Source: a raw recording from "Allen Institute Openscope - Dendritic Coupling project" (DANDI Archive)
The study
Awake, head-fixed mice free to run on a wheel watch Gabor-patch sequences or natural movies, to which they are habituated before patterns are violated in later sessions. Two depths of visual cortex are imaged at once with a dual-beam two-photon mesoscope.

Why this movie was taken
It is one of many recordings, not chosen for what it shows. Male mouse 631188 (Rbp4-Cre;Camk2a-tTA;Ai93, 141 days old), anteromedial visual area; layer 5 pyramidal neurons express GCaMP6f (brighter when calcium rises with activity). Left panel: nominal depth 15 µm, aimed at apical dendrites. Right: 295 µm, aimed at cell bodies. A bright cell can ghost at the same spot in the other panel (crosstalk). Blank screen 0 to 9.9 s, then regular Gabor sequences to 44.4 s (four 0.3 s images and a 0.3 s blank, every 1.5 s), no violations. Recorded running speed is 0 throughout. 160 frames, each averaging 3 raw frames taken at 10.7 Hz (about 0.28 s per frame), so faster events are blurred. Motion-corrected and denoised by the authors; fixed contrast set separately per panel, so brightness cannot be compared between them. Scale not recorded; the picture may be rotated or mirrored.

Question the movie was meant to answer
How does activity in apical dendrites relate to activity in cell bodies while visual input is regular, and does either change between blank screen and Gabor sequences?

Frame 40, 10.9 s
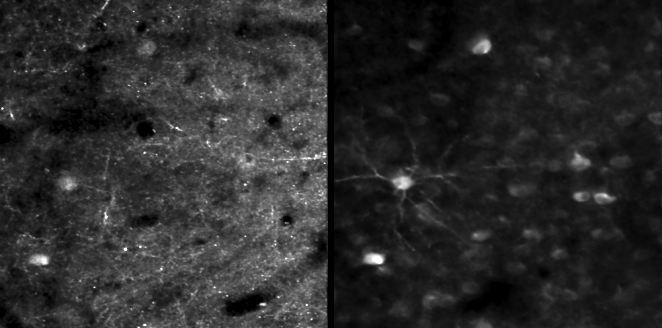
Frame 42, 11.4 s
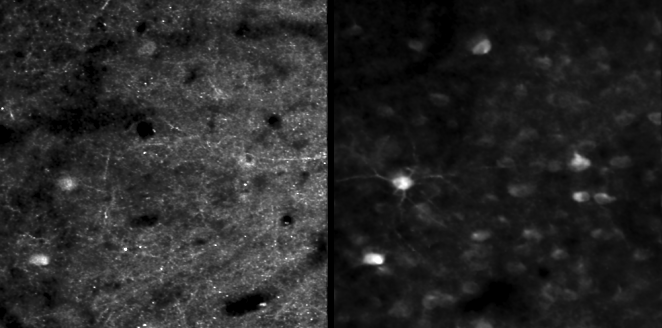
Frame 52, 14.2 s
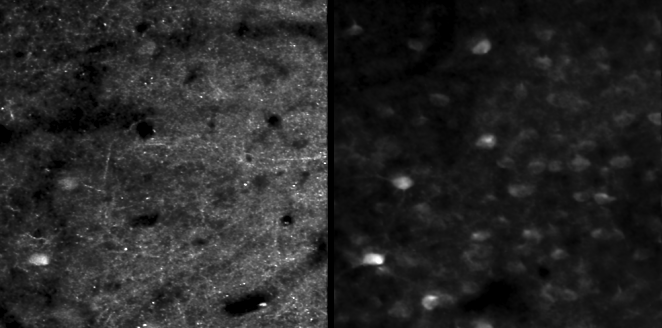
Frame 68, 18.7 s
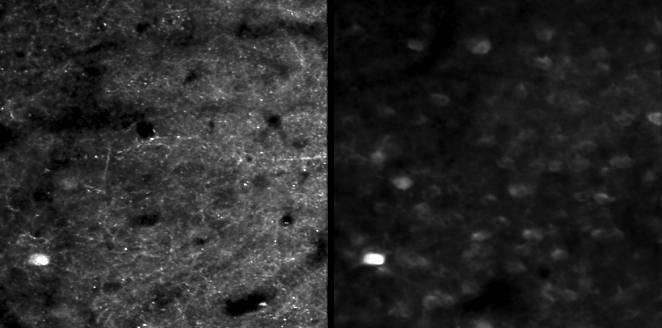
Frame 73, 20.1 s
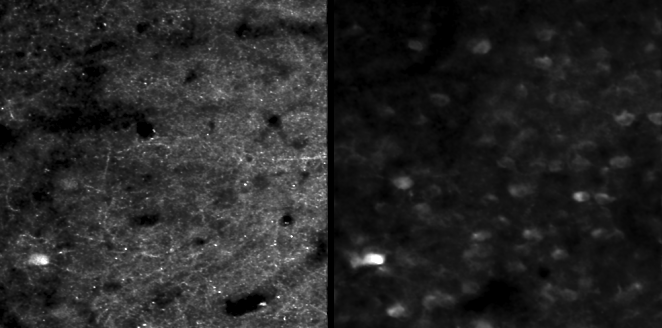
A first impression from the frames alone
A scattered set of layer 1 segments flares only in the angular cell's two strong bursts. Seen: the same separate segments light together at 10.9 to 11.2 s and 31.3 to 31.8 s, the two strong bursts of the angular soma, and stay quiet in other group bursts (19.3, 42.2 s). The deep plane barely changes beneath them. Inference: they are branches of one tuft, recruited together when its soma bursts strongly. This would be a functional soma-to-tuft match without tracing. Only two events support it, and other cells were active in both.

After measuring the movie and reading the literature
Scattered surface branches flare with one deep cell
In one 44-second recording, seven separate bits of dendrite near the brain surface flared together in both strong bursts of one deep nerve cell, but in the only repeat, 11 days later, a strong burst of what looks like the same cell lit none of the seven spots, so whether they belong to that cell is unsettled.

Layer 5 pyramidal cells send an apical dendrite to the brain surface, where it splits into a tuft. A thin optical plane cuts a tuft into disconnected pieces, so pieces that always light together may be one tuft, and a deep cell body sharing their timing may own it. The first reader proposed this for a patch of segments and an angular soma.

The only repeat test went against ownership. Eleven days later, in the same field about 5 um deeper, what looks like the same soma (footprint r=0.94) burst strongly once, and 0 of 7 sites clearly responded. The planes share at least some branches, since 4 of 4 control segments matched to two other somata fired again. The failure is not decisive: overlap between days is low, the panels shifted differently, and one control segment itself failed in one of its soma's bursts.

Within the original movie the observation is real. Seven of seven segments flare in two of two strong bursts of the angular soma, 8 to 36 times their noise. Masks drawn from one event respond in the other. They are nearly silent otherwise, apart from one segment's small rise at 19 s and a marginal shared rise at a weaker somatic event. The deep plane beneath barely changes, so crosstalk is excluded as the main cause.

The angular soma is the best of 60 deep candidates for every segment. Its correlation with their mean is 0.90, against 0.58 for the next, and stays at 0.83 after removing the population mean. No time shift and no soma from three other movies reached 0.90, although one foreign comparison reached 0.89. The neighbour active in both events bursts elsewhere without a flare. Yet both events involved many cells (13 and 7 of 60), so an unseen soma could be the owner.

I conclude that one tuft is likely (about 0.8) and that the angular soma owns it slightly more likely than not (about 0.55). Co-activation is seen; continuity, direction and mechanism are untested. Thin-plane sampling makes the pieces look scattered, 0.28 s averaging hides order, and a 44 s excerpt cannot show exclusivity.

None of this is new biology. Tuft branches of one layer 5 neuron are known to be highly correlated, coupled to the soma, and to miss small somatic events (PMC6974354). Only this untraced instance in the anteromedial area is left as new. I found no paper on this dataset. The full session and a z-stack would decide.

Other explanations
1. Tuft of a soma outside the imaged field or depth that was active in both population events. For: two events only; both were population events; the 0 of 7 repeat. Against: the angular soma's match is specific and high. About 0.25-0.3; not excluded.
2. Several neurons' branches recruited together in two network events. For: 13 and 7 of 60 deep ROIs active. Against: amplitudes repeat (r=0.93), and several other L1 branches lit in only one event. About 0.1.
3. Tuft of soma (196,244), active in both events. Against: it fires about as strongly at frames 71, 81 and 104 with no flare; r=0.58; partial r=0.53. About 0.05.
4. Crosstalk, motion or display. Against: almost no deep signal beneath; thin branched shapes; the ghost sits on the soma instead. Under 0.02. Projection: each panel is a single plane, so a thin plane makes a continuous tuft look scattered. Averaging three raw frames (0.28 s) could make events up to about 0.3 s apart look synchronous, so order cannot be read. The authors' denoising might sharpen or blend shared signals; it was not tested against raw data, but it is unlikely to create distant segments silent elsewhere. The excerpt (480 of 42,277 raw frames) could by itself make the 'only in these bursts' claim look cleaner than it is.
5. Soma misidentified between days. Against: footprint r=0.94; but the outline is rounder and the tip shorter in the later movie.

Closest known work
Nearest: PMC6974354 (opened). V1 layer 5 soma, trunk and tuft imaged semi-simultaneously: branches of one tuft correlate r=0.92, under 3% of events are branch-specific, about 40% of somatic events attenuate before the tuft, mostly small ones. Same: whole-tuft co-activation with strong somatic events. Differs: sparse labelling and reconstruction, V1; ours is dense, untraced, AM, two events. What is left as new: only this individual, unproven instance in AM.
PMC11677229 (opened): layer 5 tufts in barrel cortex segmented by temporal correlation. Same: grouping by activity. Differs: area, task.
PMC10192216 (opened): EXTRACT allows spatially discontinuous dendritic ROIs. Differs: no tuft-soma pairing in passages read.
PMC10860604 (opened): dendritic and somatic ROIs tracked across days as separate populations.
PMC13537764 (not opened, abstract only): tuft versus soma encoding in frontal layer 5 cells.
Beaulieu-Laroche et al. 2019, cited in PMC6974354, was searched for and not found openly.

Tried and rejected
Segments picked by brightness in both events: circular; replaced by one-event masks.
Tuft leading soma: in event 2 segments peak at frame 114 and soma at 115, but all rise by 113, and most peak with the soma at 41 in event 1. Averaging and slower somatic kinetics (PMC6974354) make this uninformative.
Apical tip as another cell's trunk: tip and body rise and fall together.
In rec_15983972 a weaker angular event at frames 93-94 (0.41) coincides with light near (119,224) and (210,272): 13.7 and 3.6 fixed, 24.7 and 15.9 with search. I assign these to a longer branch set following soma (194,211), but a contribution from the angular cell is not excluded.
Of the angular sites at frames 42-45 there, (210,272) shows a small rise of 3.4-4.1, within random-site range.
Blob counts: the time-shift null reaches 8 in the main movie, equal to the angular soma's count, so that count alone is not evidence.
rec_15983852 did not register: best match 0.21 vs 0.84 for rec_15983972.

